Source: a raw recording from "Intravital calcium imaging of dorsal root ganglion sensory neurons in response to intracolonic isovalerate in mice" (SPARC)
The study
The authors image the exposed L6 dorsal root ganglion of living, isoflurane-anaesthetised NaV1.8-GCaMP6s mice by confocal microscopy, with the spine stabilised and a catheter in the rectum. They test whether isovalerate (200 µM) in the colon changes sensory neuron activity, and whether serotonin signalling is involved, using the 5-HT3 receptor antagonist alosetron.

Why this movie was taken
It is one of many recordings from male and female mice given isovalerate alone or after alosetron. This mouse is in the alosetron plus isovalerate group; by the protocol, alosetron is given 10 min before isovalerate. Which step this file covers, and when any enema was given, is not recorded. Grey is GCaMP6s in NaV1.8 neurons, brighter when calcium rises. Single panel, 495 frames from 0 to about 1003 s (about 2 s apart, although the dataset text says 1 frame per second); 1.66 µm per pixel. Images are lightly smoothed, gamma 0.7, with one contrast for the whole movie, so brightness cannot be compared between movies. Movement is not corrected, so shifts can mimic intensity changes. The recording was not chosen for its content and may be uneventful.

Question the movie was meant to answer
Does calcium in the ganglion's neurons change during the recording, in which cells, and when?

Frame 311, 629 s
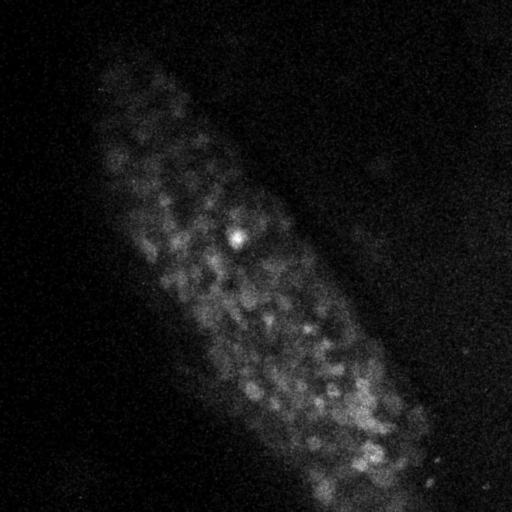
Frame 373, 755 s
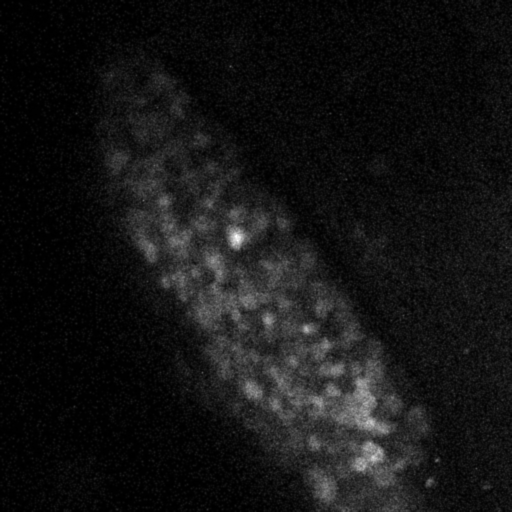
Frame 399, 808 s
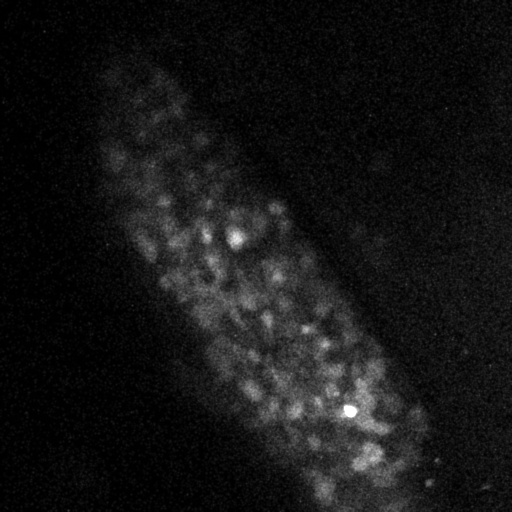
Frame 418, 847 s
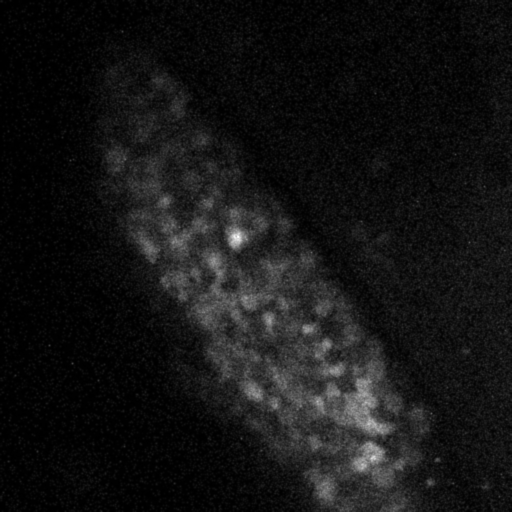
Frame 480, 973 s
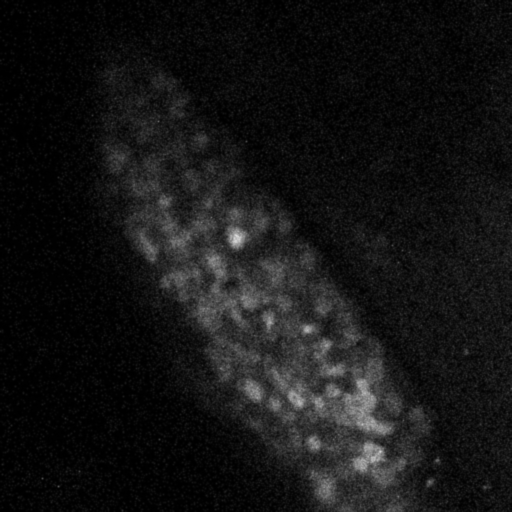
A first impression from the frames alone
One brief volley of scattered NaV1.8 neurons in an otherwise asynchronous ganglion. Seen: at 806-808 s about fourteen separated somata rise together, against one or two in a usual frame. Amplitudes differ widely, and most cells are near baseline by 814-818 s. Neighbours between them neither move nor brighten, which argues against refocusing. Established: transients this short fit a burst followed by calcium clearance and sensor unbinding. Inference: a shared input reached afferents whose somata are not grouped by position. A mechanical event (distension, viscus contraction, fluid delivery, body movement) fits better than sustained chemical drive. The background explains no such event, and stimulus times are missing.

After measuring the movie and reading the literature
One brief joint firing of scattered sensory neurons
About 13 and a half minutes into the recording, 14 of 78 active spots in one mouse's sensory ganglion began to brighten within three consecutive images (about 6 seconds), far more than chance predicts, but the recording cannot show what made them fire.

What this movie cannot tell comes first. The cause is untested: no enema time, pressure, breathing record or tracing exists for the file, and no cell is shown to serve the colon.

What is seen is a volley. Of 78 distinct sites that show calcium events, 14 begin one within three frames, 397-399, centred on 806-808 s. Random time shifts never gave more than 7. A separate image-based count finds 11 bright, soma-sized maxima and no dark ones; 101 control times never gave more than 3. The cells are scattered, their peaks range from 0.6 to 2.8 dF/F, and most halve in 1-3 frames. The decay resembles isolated events in this ganglion, so each cell probably fired briefly.

Could processing have made it? Smoothing, gamma and a fixed contrast apply to every frame and cannot create co-onset at one time. The frames were not averaged in time before I received them, so far as the file shows, and the surge appears in single frames. My drift correction and two-frame mean were applied equally to control times. Surround subtraction did create dark maxima, 15 against 11 bright at z>5; without it there are none at z>8. Movement is the remaining worry: frame 399 is the sixth most displaced of 495, 0.33 px. Part of that is brightness bias, and 17% of windows move as much over three frames. A third of a pixel would not light separate cells and let them decay, but a small twitch could have accompanied the volley.

Onsets were not perfectly simultaneous: four cells were up in frame 398 while three strong ones were flat. I withdraw my earlier estimate of 0.4 s; only the order is secure.

Three of five sister movies contain a comparable volley and two do not. The three include one female and two males, one given alosetron, so the event is not special to this mouse; that is too few to compare sex or drug, and one moves a pixel between frames. Whether the same cells return is mixed: some pairs overlap above chance, most do not.

The best inference is a shared input. A brief peripheral mechanical event is the leading class at about 50%, supported by scattered colorectal somata in L6 and L6 bladder fibres firing with contractions in rats. Spinal backfiring is not excluded. Sustained chemical drive is unlikely, although events were briefly more frequent afterwards (27 per 50 frames against 12-20).

The nearest opened paper reports synchronized DRG firing after nerve injury. What is left as new is this brief, unprompted-looking example; the source paper could not be checked.

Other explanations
1. Gasp or limb twitch exciting skin or muscle afferents: about 20% (within the 50%). For: frame 399 is the sixth largest single-frame displacement. Against: part of that is brightness bias, and 3-frame displacement is ordinary.
2. Handling or enema fluid: about 15% (within the 50%); untestable without a log.
3. Spinal origin (dorsal root reflex): about 15%. Afferent backfiring accompanies synchronous dorsal horn bursts in slices (PMC9539274). Nothing here tests it.
4. Sustained isovalerate or 5-HT drive: about 5%. Against: single, short event. Not clean: non-volley events in the 50-frame bin from 400 rise to 27 (earlier bins 12-20), then 15 in the last bin; significance not tested.
5. Local coupling or ATP spread between cells: about 3%. No visible wave at 2 s sampling.
6. Movement, focus or display artefact: about 2%. Discrete bright cells, 11 bright and 0 dark, with gain change under 1% at frames 398-401.
The remainder is unassigned.

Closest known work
Nearest opened: PMC9908980: synchronized DRG activity in awake mice after nerve injury, driven by ATP at the injury site. Same: joint DRG firing by calcium imaging. Different: sustained raised correlation after injury, versus one brief volley in a DRG with no reported nerve injury under isoflurane. Left as new: only this example in L6 Nav1.8 neurons and its appearance in 3 of 5 sister movies.
Others opened, in passages: PMC6513768, ex vivo colorectal afferents, 91% in L6, known stimuli; PMC5739434, rat L6 bladder fibres with pressure recorded; PMC9539274, dorsal horn bursts and backfiring; PMC11017743, spontaneous GCaMP6s transients in L4, says imaging permits study of coordinated firing; PMC6625980, about 4% active under anaesthesia; PMC13588332, cold responses and breathing dips. Not opened: PMC7991386.

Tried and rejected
Stagger of 0.4 s or more (in my first draft): dropped. It rested on (384,324), whose 0.04 +/- 0.09 cannot be separated from the 0.23 of an early cell. The firm neighbouring pair (277,282) and (289,205) lies 12 rows apart, about 0.05 s of scan if the frame is scanned top to bottom over the full 2 s, and scan direction and duty are not recorded.
Body jerk locked to the volley: not established.
Fixed ensemble: mixed, see novel_case.
Rhythm reset of the cell at (344,328): its rise looks like halo from a neighbour.
Second volley near frame 387: 6 unmerged or 4 merged sites, not above chance.
other2 frame 131: 11 unmerged sites passed, 5 merged did not (limit 6), though 7 bright maxima exceed the control maximum of 3.
Static specks as motion controls: too noisy. PMC10191858, guessed as the source, is unrelated.

